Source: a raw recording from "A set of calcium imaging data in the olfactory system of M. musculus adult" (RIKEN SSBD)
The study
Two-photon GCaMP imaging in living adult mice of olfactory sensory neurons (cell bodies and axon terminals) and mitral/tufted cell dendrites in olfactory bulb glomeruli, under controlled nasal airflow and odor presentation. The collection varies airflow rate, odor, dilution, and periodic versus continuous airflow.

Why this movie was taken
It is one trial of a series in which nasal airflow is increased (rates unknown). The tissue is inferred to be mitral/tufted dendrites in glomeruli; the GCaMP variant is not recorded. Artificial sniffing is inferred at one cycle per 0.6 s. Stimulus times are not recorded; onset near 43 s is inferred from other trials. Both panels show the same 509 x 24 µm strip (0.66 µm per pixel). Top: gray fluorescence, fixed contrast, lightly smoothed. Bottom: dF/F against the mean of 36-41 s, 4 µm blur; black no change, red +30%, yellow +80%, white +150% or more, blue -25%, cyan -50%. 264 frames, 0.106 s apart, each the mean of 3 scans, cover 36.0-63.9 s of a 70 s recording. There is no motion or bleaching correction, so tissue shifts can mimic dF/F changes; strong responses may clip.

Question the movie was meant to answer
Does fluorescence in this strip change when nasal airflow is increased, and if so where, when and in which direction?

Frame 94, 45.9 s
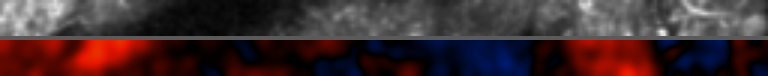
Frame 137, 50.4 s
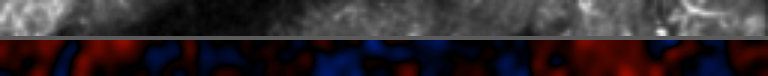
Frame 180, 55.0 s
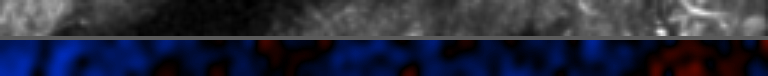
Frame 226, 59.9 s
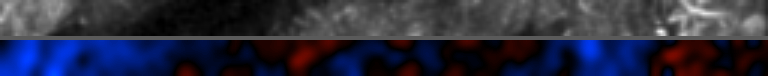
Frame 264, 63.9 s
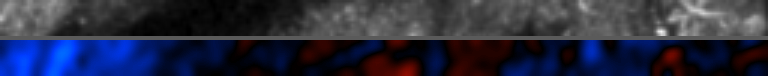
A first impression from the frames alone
Late step-down confined to the territories that were excited earlier, with loss of sniff swing. Seen: around 57-57.5 s the neuropil falls from about -10% to -18%, the flank from about -8% to -14% and the bounded stretch from about -3% to -11%, within nearly the same borders as the earlier excitation, and they stay low. The swing shrinks most clearly in the neuropil and flank, but not in the far-end dendrites. The slow sag comes first: at 53.5 s and 55.8 s neuropil peaks still reach baseline or above although its mean is falling, so mean level and swing are lost at different times. Inference: tonic sensory drive declines first and a second event then cuts the sniff-locked drive. The end of a flow step, presynaptic inhibition or a state change would fit; uniform bleaching would not.

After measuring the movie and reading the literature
Late drop mirrors the earlier airflow response
In one recording, about 14-15 seconds after increased airflow excited two patches of a mouse's smell centre, the same patches dimmed to below their starting level and pulsed more weakly with each artificial sniff, perhaps because the airflow was turned back down while they were still adapted.

Two tests the explanation needs, a flow record and a second trial, could not be run. What follows is one event in one movie, in two separated territories.

Raised nasal airflow brightens a territory at the left end of the strip (neuropil and its flank) and a bounded stretch on the right. Near 57 s the same tissue dims: 18 of 18 strongly excited 8-um blocks fall by more than 3 points, against 0 of 46 others. The neuropil goes from -8.5 to -16.3%, the flank from -6.8 to -13.1%, the bounded stretch from -2.5 to -9.9%, with borders matching the earlier excitation within a few pixels. The first low cycle starts at 57.4 s in both territories. In the left territory a fall of similar size occurs at 49-50 s as the excitation decays, so size alone does not single out 57 s there; in the bounded stretch it does.

Sniff swing also shrinks, by about 40-45% in the neuropil and half or more in the flank, at unchanged sniff period; the far-end dendrites, about 30 um beyond the bounded stretch, keep theirs. All 18 excited blocks lose over 30%, but so do 9 of 46 others, and model comparison for the bounded stretch alone favours no change. Swing is reduced, not lost, and may begin to recover by 63 s. That level sags before swing falls is seen in the neuropil; in the flank swing tracked level. A non-linear indicator could explain more than half of the neuropil loss and most of the flank loss.

Averaging three scans and a constant blur cannot make such a step, nor can bleaching. In-plane drift does not jump, and registration leaves the drop. Structural correlation does fall on the right at the step, mostly in responding tissue; slow out-of-plane drift from about 52 s is likely and may feed the slow sag. Focus is not excluded without a reference.

Cause is untested. I favour flow returning to basal while input was still adapted, about 75% for the flow offset: the response borders are reused, both territories change together, and the interval from the first raised to the first low cycle is 15.0 s, a post hoc figure that becomes 13.8 s if counted from the large response. Against it, mean recovery is slight and dendrites weakly excited at onset show no offset step. A spontaneous inhibitory or state change remains at about 12%.

The nearest papers opened report flow-dependent bulbar activity (PMC3027679) and reduced glomerular responses after prolonged odour (PMC4585128). What might be new is a below-baseline level with reduced swing limited to airflow-excited glomeruli. The probable source, Iwata et al. 2017, and Wu et al. 2017 were not readable and could already show it.

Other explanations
1. Bleaching: cannot be abrupt, territorial, or spare dendrites and round body. Under 3% for the step; may add to the sag.
2. Tissue or focus shift, about 6% for the step. In-plane drift is 1-2 px since baseline with no jump at 57 s (right dx -1.34 to -1.38, dy -1.17 to -1.25), and registered data keep the drop (neuropil -8.7 to -19.9%, bounded -4.8 to -15.8%). Against my reading: structural correlation of the whole right side falls from 0.971 to 0.946 across the step. Splitting it, the bounded stretch falls 0.978 to 0.967, while the non-responding far right changes 0.969 to 0.967 and the middle declines gradually (0.970, 0.959, 0.951, 0.949), so most of the jump is in responding tissue, but slow out-of-plane drift from about 52 s is likely and may cause part of the slow sag. Vertical sniff-locked motion also grew in the left region after the step (0.05 to 0.21 px). No z-reference exists to exclude focus.
3. Indicator non-linearity (swing falls because mean falls): a likely contributor. Pre-step swing tracks mean (r=0.62 neuropil, 0.78 flank), and extrapolation accounts for more than half of the neuropil loss (7.2 to predicted 5.6, observed 4.3) and most of the flank loss (4.1 to 2.3, observed 1.6) over 46.6-56.6 s.
4. Spontaneous presynaptic inhibition or state change without flow change: about 12%; must coincide with exactly the flow-responsive territories.
5. First reader's two-event scheme: the order of mean and swing is seen in neuropil, but the later event lowers both, and neither event's cause was tested.
6. Sniffing stopped: excluded by unchanged dendrite modulation.

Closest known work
Nearest that I opened: PMC3027679, Courtiol 2011 (selected passages): simulated nasal flow in rats; flow rate reshapes mitral/tufted activity, and airflow itself drives respiration-related activity. Differs: electrophysiology; no within-trial flow offset or undershoot in the passages read.
PMC4585128, Ogg 2015 (passages): after 30 s odour, glomerular GCaMP2 responses fall to about 70% at 1 min, recovering by 6 min, attributed to sensory neurons because nerve stimulation was spared. Same: reduced gain after a prolonged stimulus. Differs: odour, not airflow; test pulses.
PMC12506969, 2025 (passages): bulbar GABAergic signals grade with airflow and return to baseline. Differs: cell type; no below-baseline level in the passages read.
PMC7378796, 2020 (passages): sniff-locking of input and output neurons in GCaMP6f.
PMC9354957 (passages): cites Iwata 2017 for epithelium imaging only.
PMC3398873, Courtiol 2012 (term search, no match).
Unread: Iwata 2017; Wu 2017 PMC6596515 (not available), both likely relevant.
Left as possibly new: below-baseline level plus reduced sniff swing limited to airflow-excited glomeruli, seen once.

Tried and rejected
Duplicate frames and clipping: clean. First registration script failed, replaced. Display decoding: the gray panel agrees. Averaging: each frame is 3 scans (0.106 s), giving about 5-6 frames per sniff; the dF/F panel has a 4 um blur. Constant averaging cannot create a step or a territorial swing loss, but blurs borders by microns, makes neighbouring blocks dependent and may slightly damp swing equally throughout. The 28 s excerpt hides any recovery after 63.9 s and rules out a long baseline: only 3 baseline windows for the sliding map test, in which |r| already reached 0.77 with steps of +1.2 to +2.0, so the correlation alone is weak evidence; sign, size and timing matter. A rise in the middle neuropil at the step (registered -6.5+-0.6 to -4.4+-0.7) could be release from inhibition or drift and is not used. Not run because impossible here: flow alignment, other trials, red marker, z-reference.

